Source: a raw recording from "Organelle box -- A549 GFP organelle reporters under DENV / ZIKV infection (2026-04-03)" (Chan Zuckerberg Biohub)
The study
Live A549 human lung adenocarcinoma cells, each well carrying one GFP-tagged organelle marker, were imaged in 3D on a spinning-disk confocal in two uninfected wells, one dengue-virus well and one Zika-virus well.

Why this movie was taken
It is one of 9 fields of the dengue well C5 with this marker, part of a collection for comparing organelles across conditions; it was not chosen for what it shows. Left panel: GFP-tagged GOLGA2, marking the Golgi apparatus, as the archive's maximum projection, which may not span the cells' whole depth (gamma 0.7, fixed contrast; brightest parts can saturate). Right panel: label-free phase of the same field, one plane, reconstructed from brightfield. There are only 4 frames, at 0, 6, 12 and 18 h after the first; filming began a few hours after virus was added, dose not given. Scale 0.352 µm per pixel. No channel reports which cells are infected. Cells can move, divide or detach unseen between frames, and bleaching, drift and focus are uncorrected. Fields of one well may overlap and are not independent replicates.

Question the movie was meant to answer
What, if anything, happens to the Golgi marker and to the cells' appearance over 18 h in a dengue-virus-exposed well?

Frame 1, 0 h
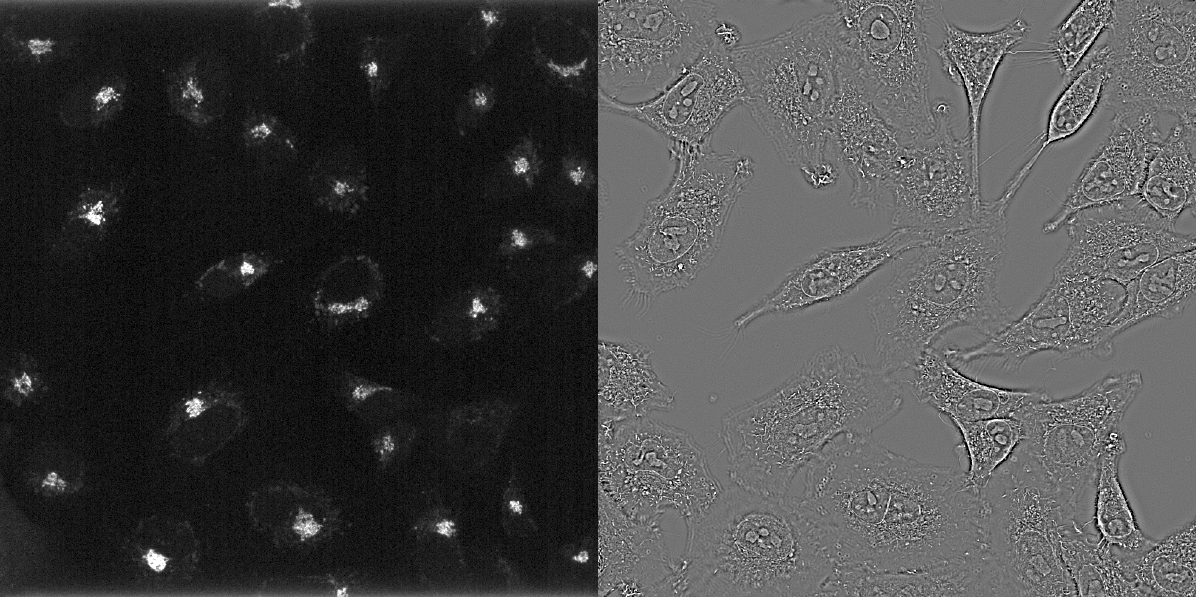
These A549 cells keep their Golgi as a compact stack network beside the nucleus, the arrangement expected of interphase cells with working microtubules. GOLGA2 (GM130) is a cis-Golgi matrix protein that helps tether incoming ER-derived vesicles and link stacks into a ribbon, while dynein gathers the stacks around the centrosome. Dengue virus, from other work, replicates on remodelled ER membranes, buds into the ER, and sends its particles through the Golgi, where glycans are processed and furin cleaves prM. The experiment therefore asks whether infection, or its stress, disperses, compacts or dims this organelle.

At this first time point, a few hours after virus addition, most cells hold one bright, lobed GOLGA2 cluster with a few outlying puncta. One large cell instead drapes its ribbon along one side of the nucleus, with fainter marker around the rest of the nuclear outline; a few others show similar dim rims. This probably reflects ordinary variation in cell shape and expression, and cannot be assigned to virus. In phase, the subconfluent cells are mostly flat and adherent, some spindle-shaped, with clear nuclei and nucleoli and granular cytoplasm. There is no widespread rounding or lysis, but healthy appearance does not exclude early infection, and no channel identifies infected cells.

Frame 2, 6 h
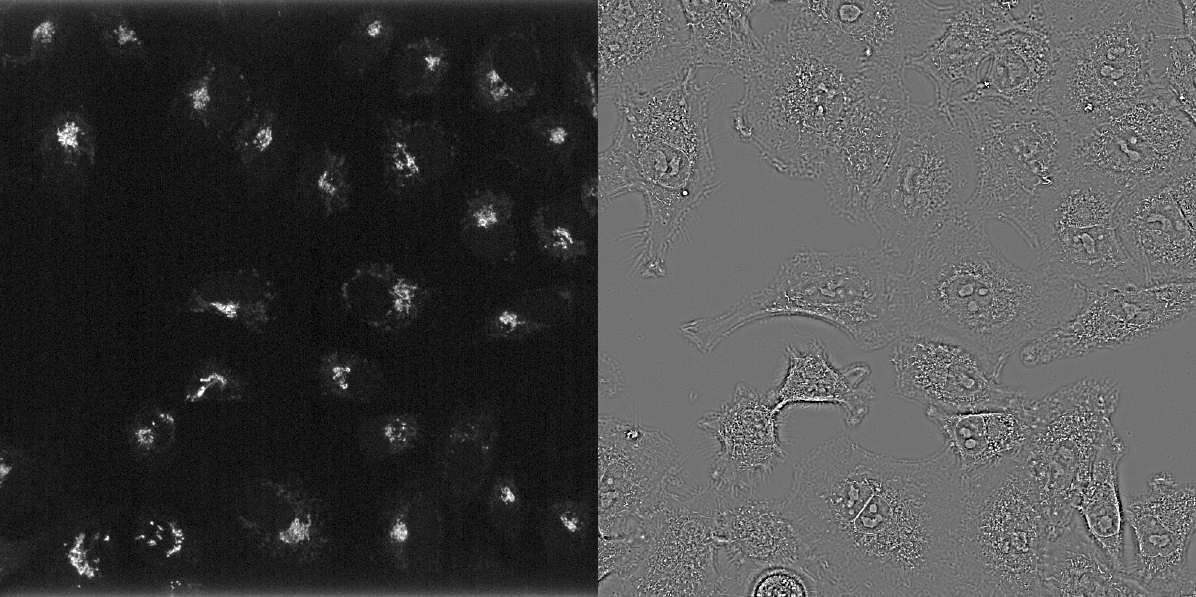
Over these 6 h most cells keep a juxtanuclear Golgi and GOLGA2 is not obviously lost, but the ribbon begins to open out. The typical cluster widens from about 1.9 to 2.4 µm in radius, and about a third of clusters are now open or gapped where almost none were before. Cell spreading, stress or infection could each loosen the links between stacks. In the large central cell, by contrast, the stacks that draped one side of the nucleus now gather into a lobed cluster on another side, a dim rim persisting. The spindle cell beside it has flattened, and its Golgi is stretched along its concave edge.

The strongest dispersal is in two pairs of cells. Two flat neighbours carry bright, separate Golgi pieces, and two small, contracted cells touch, one with a curved ribbon, the other with a split cluster. Each pair appears to occupy the place of one flat cell with a single Golgi, so both have probably just divided: mitosis disassembles the Golgi and daughters rebuild it. The divisions fell between frames. One cell near the flat pair has rounded up, with a few GOLGA2 puncta, either for mitosis or detachment. Neither is evidence of dengue by itself.

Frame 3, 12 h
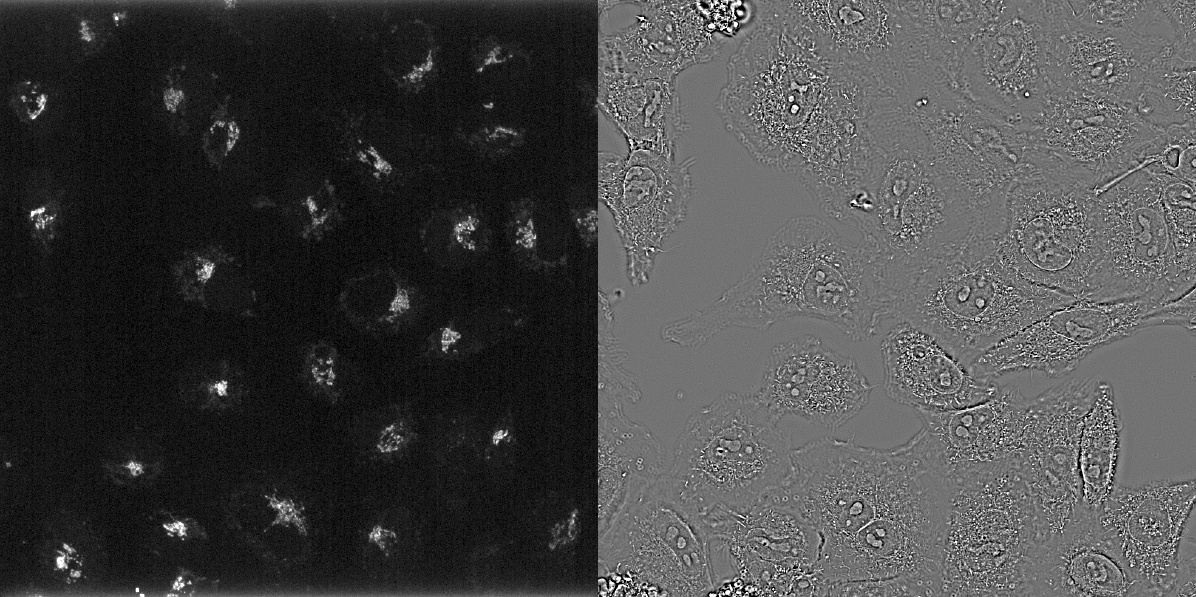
The Golgi is now at its loosest across the field, even though the recently divided cells have regathered theirs. The typical cluster has widened to about 2.8 µm in radius, and roughly half are open rings, strands or gapped groups rather than solid clusters, though still beside the nucleus. In uninfected wells of this archive clusters stay near 2 µm, so the loosening is not simply due to time in culture. Weaker links between stacks or expanded cisternae could produce it; whether virus does so is a guess without an infection marker.

The daughter pairs run the other way. The two contracted, touching cells have separated and flattened, and each now holds a single compact cluster. The two flat neighbours have also consolidated, one almost completely, the other with a few separate pieces. This strengthens the post-mitotic reading: daughters probably used dynein to draw stacks together and relinked them.

The large central cell retains its cluster and dim rim, the former spindle cell has gathered its stretched Golgi beside the nucleus, and a narrowing cell beside the central one has looser pieces. Dark, granular, rounded clumps at the field's edges suggest cells dying or detaching. The rounded cell's fate is unclear.

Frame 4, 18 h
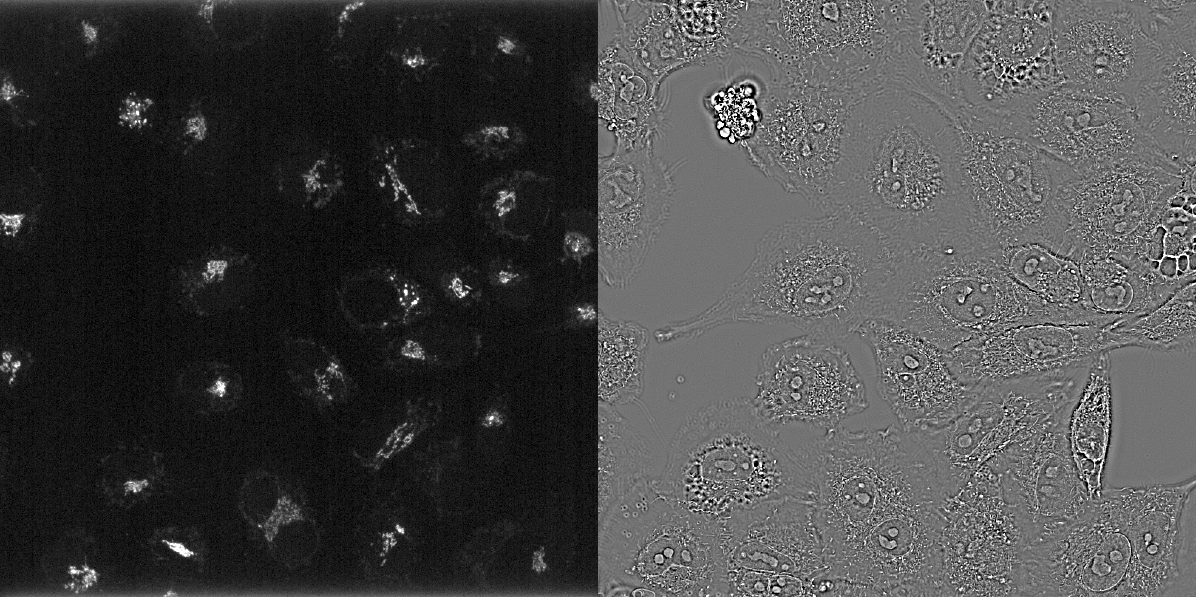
By 18 h most cells still keep a juxtanuclear Golgi, slightly tighter than at 12 h but looser than at the start, about 2.6 µm in radius, and some cells now show injury. The large central cell's cluster has broken into bright, rounded GOLGA2 spots while its dim rim persists. Its stacks may have unlinked or swollen. Ribbons also unlink in G2 before mitosis [PMC10941482], and this cell's nucleus and nucleoli still look intact, so early preparation for division is possible too. In two other flat cells the ribbon now lies in long strands.

Several cells have newly become vacuolated. One is a daughter from the pair that was contracted and touching at 6 h: vesicles surround its nucleus, yet its Golgi stays gathered, so vacuolation does not require Golgi dispersal. Swollen ER or endolysosomes are possible sources. A blebbed, rounded clump with scattered puncta now lies where two flat cells overlapped at 12 h and only one remains, so the other has probably died with its Golgi fragmented, although autofluorescence could contribute.

Two small neighbours with separate compact Golgi probably descend from the round-nucleated cell seen there at 12 h, though division was missed. Vacuolation and death are compatible with dengue's cytopathic effect, but no infection label ties them to virus.

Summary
A549 cells hold their Golgi beside the nucleus because dynein draws stacks inward along microtubules and matrix proteins such as GOLGA2 help link them into a ribbon. At 0 h nearly all cells showed one compact cluster, about 1.9 µm in radius, and the flat, adherent cells looked largely healthy. By 6 h many clusters had begun to open (2.4 µm). Two pairs of cells, each apparently in the place of one earlier cell, carried separated pieces, as daughters do after mitosis, and one cell had rounded up. By 12 h the daughters had mostly regathered their stacks, while the typical Golgi elsewhere was at its loosest (2.8 µm), with about half forming rings, strands or gapped groups. Rounded, granular clumps at the field edges suggested dying or detaching cells. By 18 h clusters were slightly tighter (2.6 µm), several cells had become vacuolated, a blebbed clump with scattered puncta had probably replaced a flat cell, and the central cell's cluster had broken into bright spots. The Golgi thus loosened widely without leaving the nucleus, and overt injury was limited to some cells.

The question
The movie answers this partly. The Golgi marker is not obviously lost and juxtanuclear clusters persist, but they spread and open from 6 h, most strongly at 12 h. A second field of the dengue well does the same (about 2.1 to 2.9 µm), whereas four fields from the two uninfected wells stay near 2 µm throughout. Cell appearance changes too: rounded clumps at 12 h and clear vacuolation and blebbing at 18 h, with more such damage in the second dengue field than in the uninfected ones. In other cells dengue or Zika infection, or dengue NS1 alone, spreads GM130 staining as a Golgi stress response, though infection was examined at 48 h [PMC8648732]. Dengue is therefore a plausible cause, not a demonstrated one: infected cells are unmarked, there is only one dengue well, its fields are not independent, and well-to-well differences in spreading could contribute. Six-hour gaps hide division and death, and small intensity changes cannot be judged with bleaching and focus uncorrected.

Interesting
1. One daughter of a pair that had probably just divided at 6 h rebuilt a compact Golgi by 12 h and is ringed by vacuoles at 18 h, its Golgi still gathered. Its vacuoles probably arise from ER or endolysosomes rather than Golgi breakdown. The sequence is clear, the source uncertain. ER and LAMP1 markers with dengue NS3 or envelope staining, alongside uninfected cells, would test it.

2. Two nuclei lie close together in what looks like one large cell in every frame, with one Golgi between them. A straight line where they touch is visible until 12 h and gone at 18 h, when they have parted. A binucleate cell may share one microtubule-organizing centre or clustered centrosomes. I am moderately confident; two tightly apposed cells remain possible. Membrane and pericentrin labels would decide.

3. The central cell keeps a dim perinuclear rim throughout, even as its main cluster changes from draped ribbon to lobes to spots. Uninfected cells show similar rims, so the rim need not be viral; it may be peripheral stacks, ER-associated tag or background. Similar bright spots appear in a few contracted or rounding uninfected cells, so the spots are not specific to virus either. Endogenous GM130, a trans-Golgi marker and an ER marker in 3D, with a cell-cycle marker, would distinguish these.

